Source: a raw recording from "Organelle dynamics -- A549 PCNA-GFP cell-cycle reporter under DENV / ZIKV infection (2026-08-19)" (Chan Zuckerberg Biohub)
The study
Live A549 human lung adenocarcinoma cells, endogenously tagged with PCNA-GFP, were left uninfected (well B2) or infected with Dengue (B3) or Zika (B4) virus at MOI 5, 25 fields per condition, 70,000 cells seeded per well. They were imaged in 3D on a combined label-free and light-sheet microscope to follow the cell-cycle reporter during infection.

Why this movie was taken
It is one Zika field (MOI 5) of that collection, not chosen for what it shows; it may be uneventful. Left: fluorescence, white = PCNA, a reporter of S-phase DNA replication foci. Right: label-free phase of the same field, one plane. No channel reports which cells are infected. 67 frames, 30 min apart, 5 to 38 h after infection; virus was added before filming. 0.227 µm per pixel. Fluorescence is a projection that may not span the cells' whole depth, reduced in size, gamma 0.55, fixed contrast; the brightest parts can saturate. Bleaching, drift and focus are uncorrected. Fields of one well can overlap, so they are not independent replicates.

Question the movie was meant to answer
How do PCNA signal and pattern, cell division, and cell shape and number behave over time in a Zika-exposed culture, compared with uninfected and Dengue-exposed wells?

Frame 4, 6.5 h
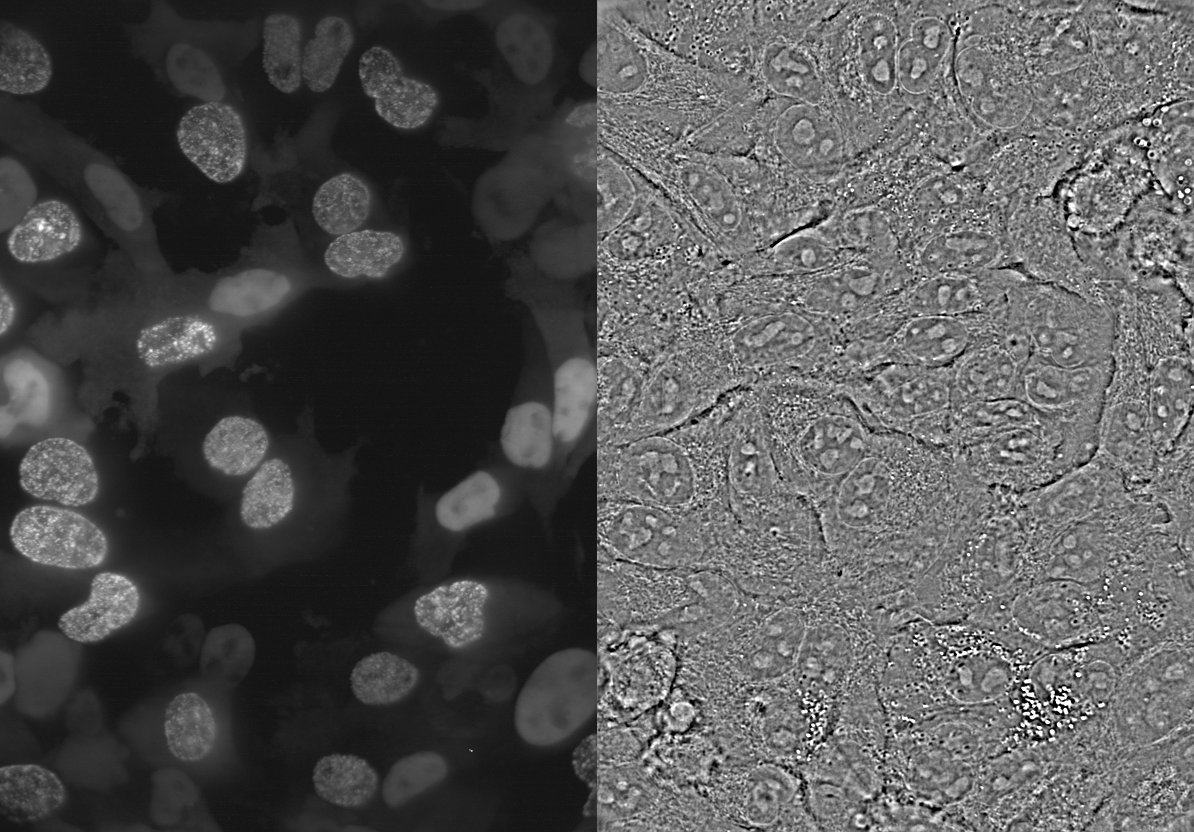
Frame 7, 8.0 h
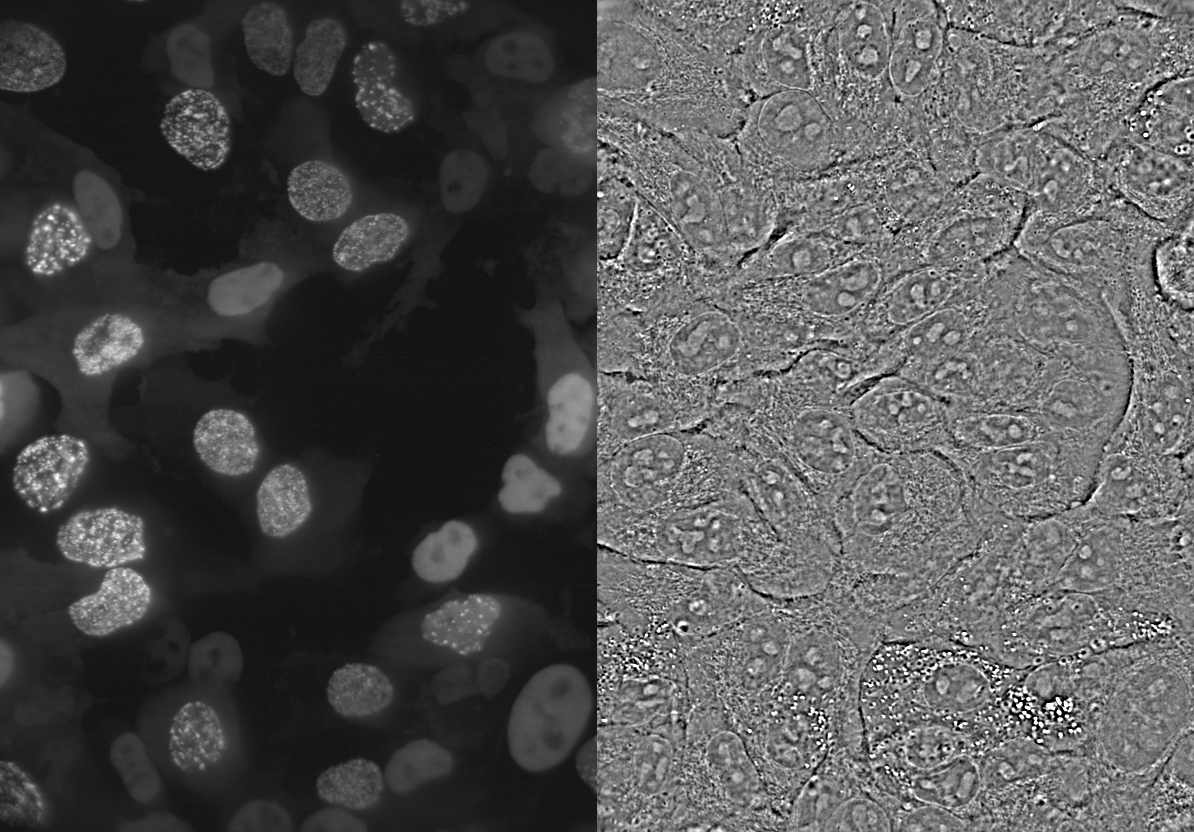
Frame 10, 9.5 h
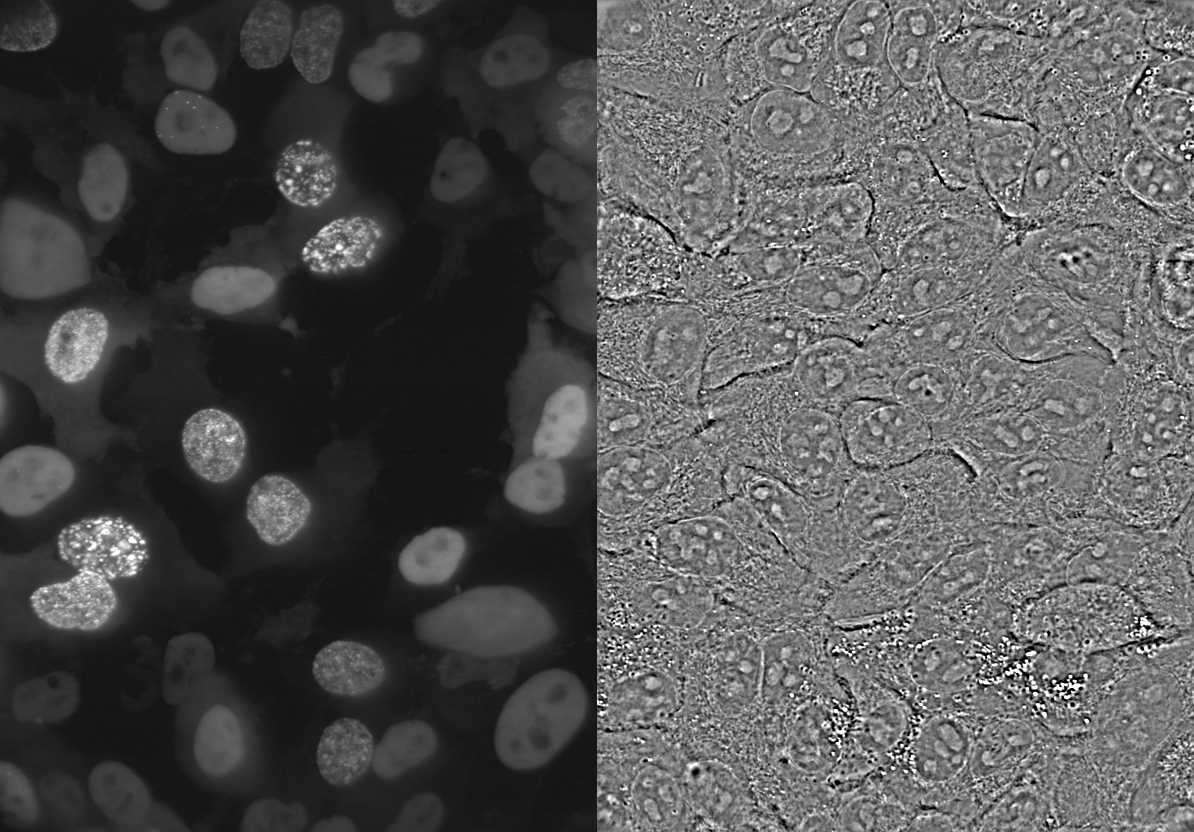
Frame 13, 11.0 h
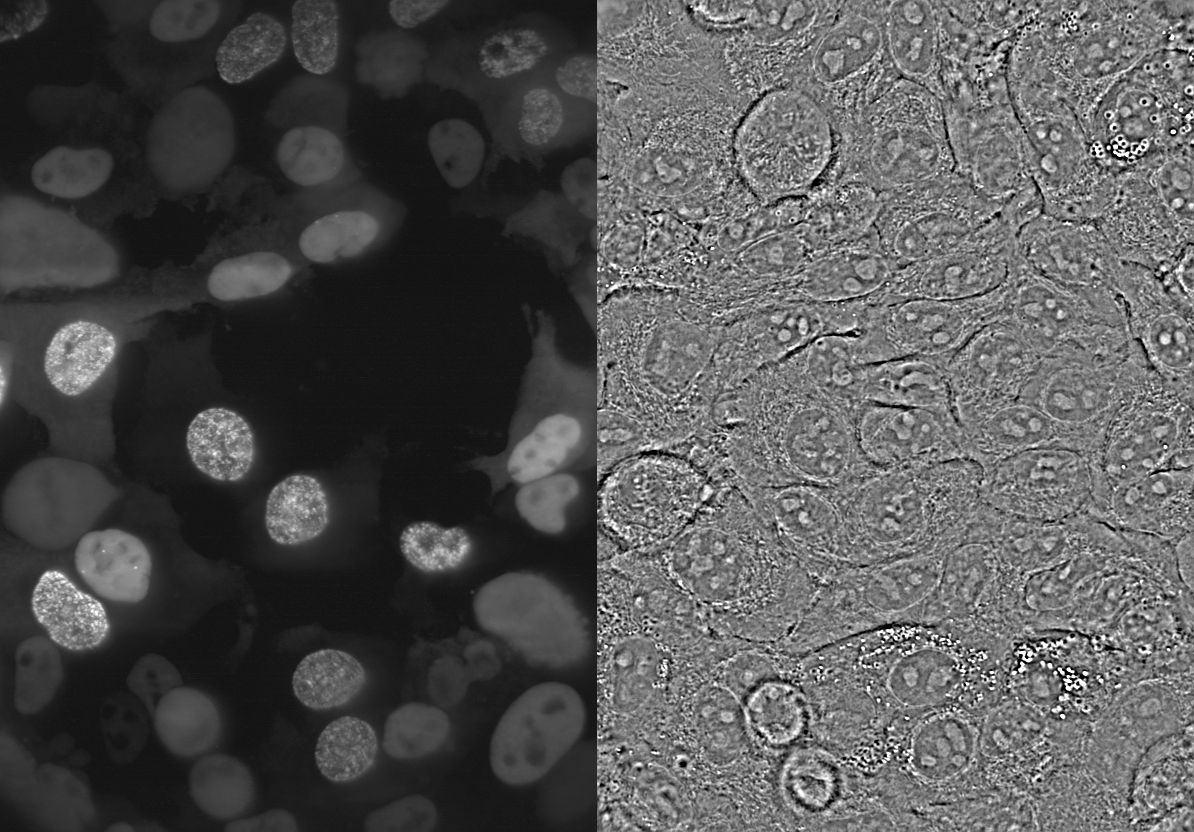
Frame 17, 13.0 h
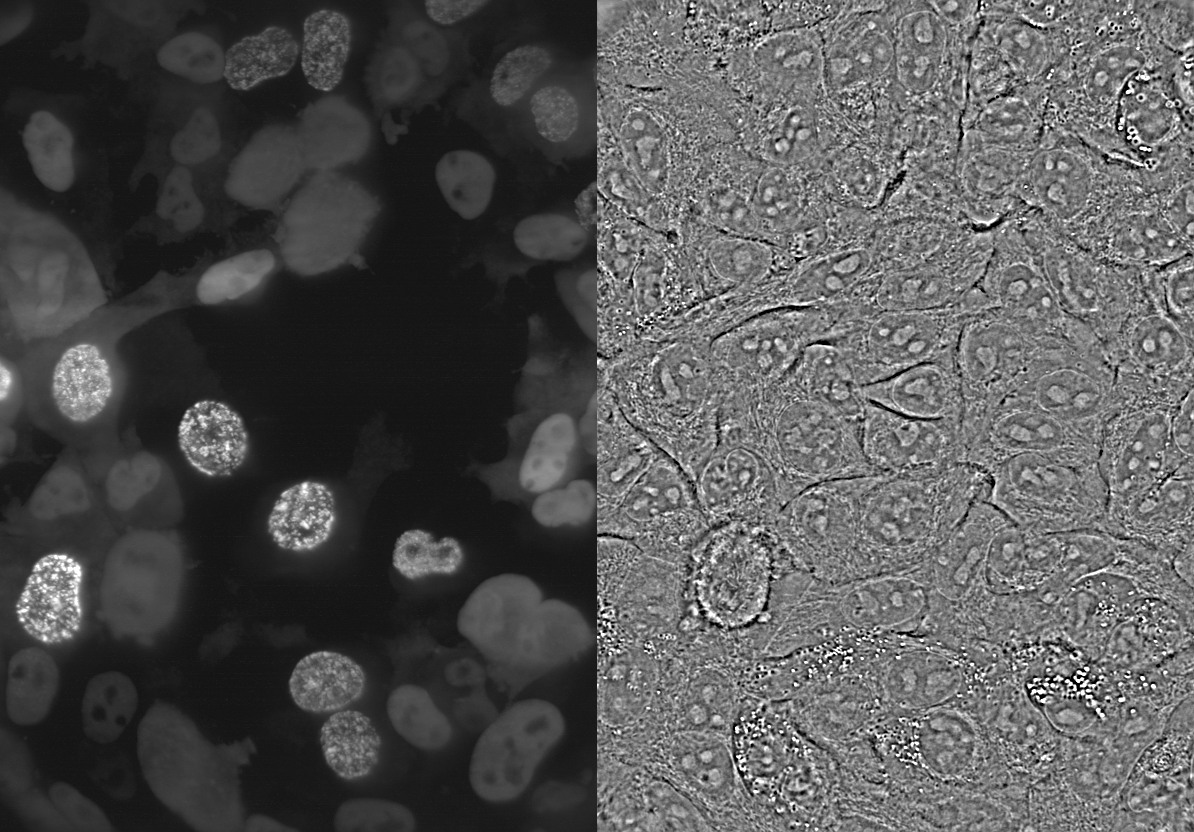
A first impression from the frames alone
Two replicating cells both die about 11 h after PCNA loading, while each smooth neighbour survives. Seen: one nucleus gains foci at 6.5 h, stays densely focal and becomes a compact bright body at 17.5 h. Another gains foci at 24.5 h, appears narrower by 35.0 h and is gone by 36.0 h, with fragments noted at 35.5 h. Both die before the sparse-spot collapse shown by cells that complete S. The adjacent smooth nucleus outlives each of them. Inferred: a cell may fail at a particular stage of a prolonged S phase, for example through fork exhaustion or failure in late-replicating DNA, rather than at a fixed time after virus addition. Two cases may be coincidence, and infection status is unknown.

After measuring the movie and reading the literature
Some virus-exposed cells die while copying DNA
In one Zika-exposed field, 2 of 23 cells seen to start copying their DNA died 11 hours later, but across two Zika fields 9 of 35 such cells died anywhere from 3.5 to 16 hours after starting, so the matching times may well be chance.

Two of 23 cells seen to enter S phase in this Zika-exposed field died with replication foci still present, each 11.0 h after foci appeared. One is focal at 17.0 h and a shrunken bright body at 17.5 h; the other is intact at 35.0 h and in pieces at 35.5 h. Projection, gamma or excerpting did not create these deaths: blebbing appears in the separate single-plane phase image, and every frame was viewed around each event. Projection, saturation and 30-min sampling do limit foci contrast and shift onset by up to about half an hour.

What cannot be claimed comes first. I did not measure death outside S, no marker shows infection, apoptosis or fork damage, and there is one well per condition. So a special S-phase failure and its cause are untested.

The neighbour contrast does not hold. The first neighbour was itself in S when the cell died, and a smooth-nucleus cell near the second also died. A nucleus that began S in the second cell's own frame was still replicating 13.5 h later. Nor is a prolonged S shown: completers in this field took a median 12.9 h, though that excludes slow nuclei still unfinished at 15.5-17 h.

In field 0109, 7 of 12 entrants died, at 3.5 to 15.75 h; in one Dengue field 4 of 9, at 5 to 12.25 h; in two uninfected fields 0 of 10 distinct entrants. The exact 11 h does not recur in those fields. For this field alone, 2 of 23 against 0 of 10 is no evidence of a virus effect.

The strongest evidence against my coincidence reading is that 7 of 9 Zika deaths came after 8 h of S: 4.9 against 0.76 per 100 cell-hours, p=0.012. This softens to 0.041 and 0.074 when early hours are removed, and to 0.052 and 0.13 for the fields separately. These values are too small: the split was post-hoc, and two adjacent cells shared both onset and death frames, while another adjacent pair died one frame apart. Dengue shows no clustering (p=0.92), and I withdraw the pooled 0.029 because of a data-entry error.

I therefore prefer death at mixed times, some of it in S, at about 60%, and keep rising risk with S age as a minority hypothesis. PMC9093132 is nearest: Zika-linked DNA damage and mitotic death in neural progenitors. Aligning deaths to S entry was not found in print. A blinded count of all 75 fields, modelling S age and elapsed time together and including non-S cells, would decide.

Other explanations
1) Risk rises with S age: about 22%. For: the hazard excess and a clustering p=0.061 for Zika. Against: post-hoc, small n; clustering p=0.32 in 0109 alone and 0.92 in Dengue; deaths at 3.5, 5 and 7.75 h. The deaths are not independent: two 0109 neighbours began S in the same frame and died in the same frame (f29), and another adjacent pair died at f47-48, so all p values are too small.
2) Time since infection or viral load sets death: about 9%. For: the S-age excess weakens when early hours are dropped; S age and elapsed time rise together. Against: deaths run from 17.5 to 35.5 h, though unsynchronised infection would allow that. No model with both clocks was fitted.
3) Local influence of dying neighbours, light damage or well effect: about 8%. For: the adjacent pairs above; one well per condition; uninfected fields are sparser. Against: no S death in uninfected fields filmed alike.
4) Swap, focus loss or drift for A and B: under 1%.

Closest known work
Nearest opened: PMC9093132 (passages only). Zika in human neural progenitors raises a DNA-damage marker without checkpoint activation and, by its title, causes mitotic catastrophe. Same: virus-linked death of cycling cells. Differs: death at mitosis, another cell type, no alignment of single cells to S entry. What would be left as new is only that alignment in A549, and it is not established here.
PMC3447815 (passages only): PCNA live imaging stages S, 7.2 h in HeLa, at least twice as long in hydroxyurea. Same method; no virus.
PMC5464964 (searched terms gave nothing relevant): endogenous PCNA reporter.
Not opened, openings only: PMC8024479 (flavivirus apoptosis review), PMC5133962 (Zika, p53 and genotoxic stress in neural progenitors), PMC9606669 (Zika and DNA-PKcs in epithelial cells).
No paper found aligned flavivirus-associated death to S entry; the search covers open papers only.

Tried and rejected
All 40 calls are spent, so the faults below were found on rereading and not rerun.
Faults in my cohort: (a) one uninfected cell was probably entered twice (other6 #9 and track 21, same frame, 37 px apart); without it, 10 onsets, 9 completed, median 14.75 h, range 13.5-19.5 h by hand. Another uninfected duration rests on a track that may have switched, and several edge-leaving onsets were left out. (b) One Dengue completion was entered at 23.5 h; the strip shows about 12 h, so the pooled clustering p=0.029 in a check is withdrawn. (c) One 0109 completion (#9) is an assumed link; its death-free time enters the hazard.
Rejected or failed: automatic track ends (over-linking); first onset scan gave no output; overlap test failed its positive control (0.118). One 0109 cell loses foci 2.5 h after onset without seen death and was censored. One 0109 cell died in the sparse-spot stage (15.75 h), against a death only before it. Annotation was by one reader, by eye, unblinded.
Not run: S against non-S hazard, two-clock model, censoring-adjusted S duration, blinded recount of all fields.

